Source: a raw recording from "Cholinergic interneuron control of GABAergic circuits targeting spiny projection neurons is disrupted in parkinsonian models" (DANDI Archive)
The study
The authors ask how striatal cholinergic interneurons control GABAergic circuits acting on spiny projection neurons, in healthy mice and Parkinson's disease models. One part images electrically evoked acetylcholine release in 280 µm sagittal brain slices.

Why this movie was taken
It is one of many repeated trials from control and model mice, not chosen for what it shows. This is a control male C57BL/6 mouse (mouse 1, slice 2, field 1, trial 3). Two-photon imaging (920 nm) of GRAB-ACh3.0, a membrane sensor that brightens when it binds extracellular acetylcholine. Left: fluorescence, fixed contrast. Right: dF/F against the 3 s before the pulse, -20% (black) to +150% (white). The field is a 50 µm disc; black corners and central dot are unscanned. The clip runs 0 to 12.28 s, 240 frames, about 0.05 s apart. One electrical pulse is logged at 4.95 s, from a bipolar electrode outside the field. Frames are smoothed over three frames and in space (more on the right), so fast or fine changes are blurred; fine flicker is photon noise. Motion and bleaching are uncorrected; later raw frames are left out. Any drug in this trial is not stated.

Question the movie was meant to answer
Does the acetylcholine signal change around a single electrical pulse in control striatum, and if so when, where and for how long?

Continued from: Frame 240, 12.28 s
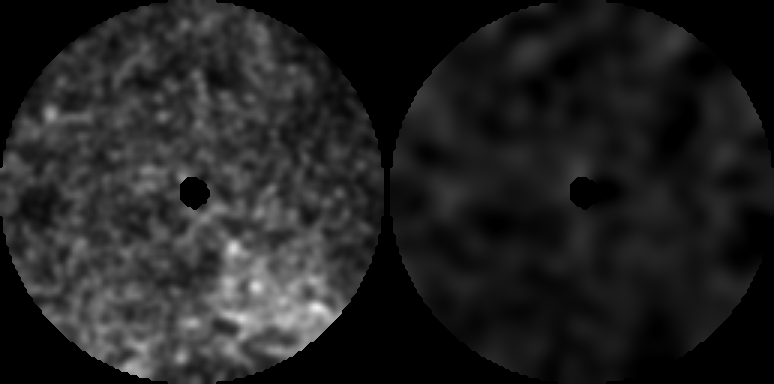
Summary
Striatal cholinergic interneurons send dense axons through this neuropil, where GRAB-ACh3.0 on cell membranes reports the acetylcholine they release. For almost 5 s the tissue was at rest: weak dF/F patches came and went like photon noise, and no shared release or pause was seen, only a slow dimming of the whole field from about 8% above the reference to 1-2% below it. Around the pulse logged at 4.95 s, acetylcholine rose across most of the field. The field average peaked near 38% dF/F at 5.04 s (about 40-60% in central neuropil at 4.98 s), had halved by about 5.2 s and was near rest by 5.60 s. Many varicosities probably released almost together, once. In other work blocking cholinesterase prolongs this signal (PMC13449880), so free transmitter probably fell before the sensor dimmed; neither clearance nor the route of axon excitation was tested here. The neuropil then went on dimming slowly, to about 5-6% below the reference by 12.28 s, with no second shared release. Because this slide began before the pulse and occurs in other control fields, bleaching is the likeliest cause; a slow fall in tonic acetylcholine is not excluded.

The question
Yes: the acetylcholine signal rises once around the pulse. The movie answers this clearly for timing and duration in this trial, and partly for location. A faint lift at 4.88 s is best read as smoothing of the response backward in time; the rise is clear at 4.93 s, strongest around 4.98-5.04 s, already falling at 5.09 s and close to baseline at 5.60 s. About a tenth of the response remained then, and it was gone within roughly 1 s. It covers more than four-fifths of the 50 µm disc but is about a third as strong in a sector along one edge that includes the outer densely labelled band. The centre leads the edge in the first frame; other control fields do the same, so this is probably scan order, not outward spread. Its limits beyond the disc are unseen, and one trial cannot show how reliable it is.

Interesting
1. One edge sector, nearly a fifth of the disc, gained only about 10-18% dF/F while neighbouring neuropil gained 45% or more. It includes the outer dense band and duller neuropil beside it, whereas an equally bright strand leading inward gained nearly 60%, so labelling density does not set the response. Cholinergic axons may be sparse there or fewer were recruited. The difference is sure, the cause is not. Applying saturating acetylcholine would test sensor capacity; staining for choline acetyltransferase would map axons.

2. The signal halved in about 0.18 s after its peak, much as in three other control fields. Clearance or sensor unbinding could set this pace. I am confident of the decay and its rate, apart from slight blurring by smoothing. Partial cholinesterase block should slow it if clearance is limiting.

3. Measured against the slow slide, no dip larger than about 1% and no rebound followed the response, although pauses in slices last about 0.6-1.1 s after brief thalamic excitation (PMC12187130). A shared interneuron pause was absent, or tonic acetylcholine was too low to reveal one. Confidence in the cause is low. A muscarinic antagonist that blocks the sensor would measure its resting occupancy, and cell-attached recording during the pulse would show any pause.

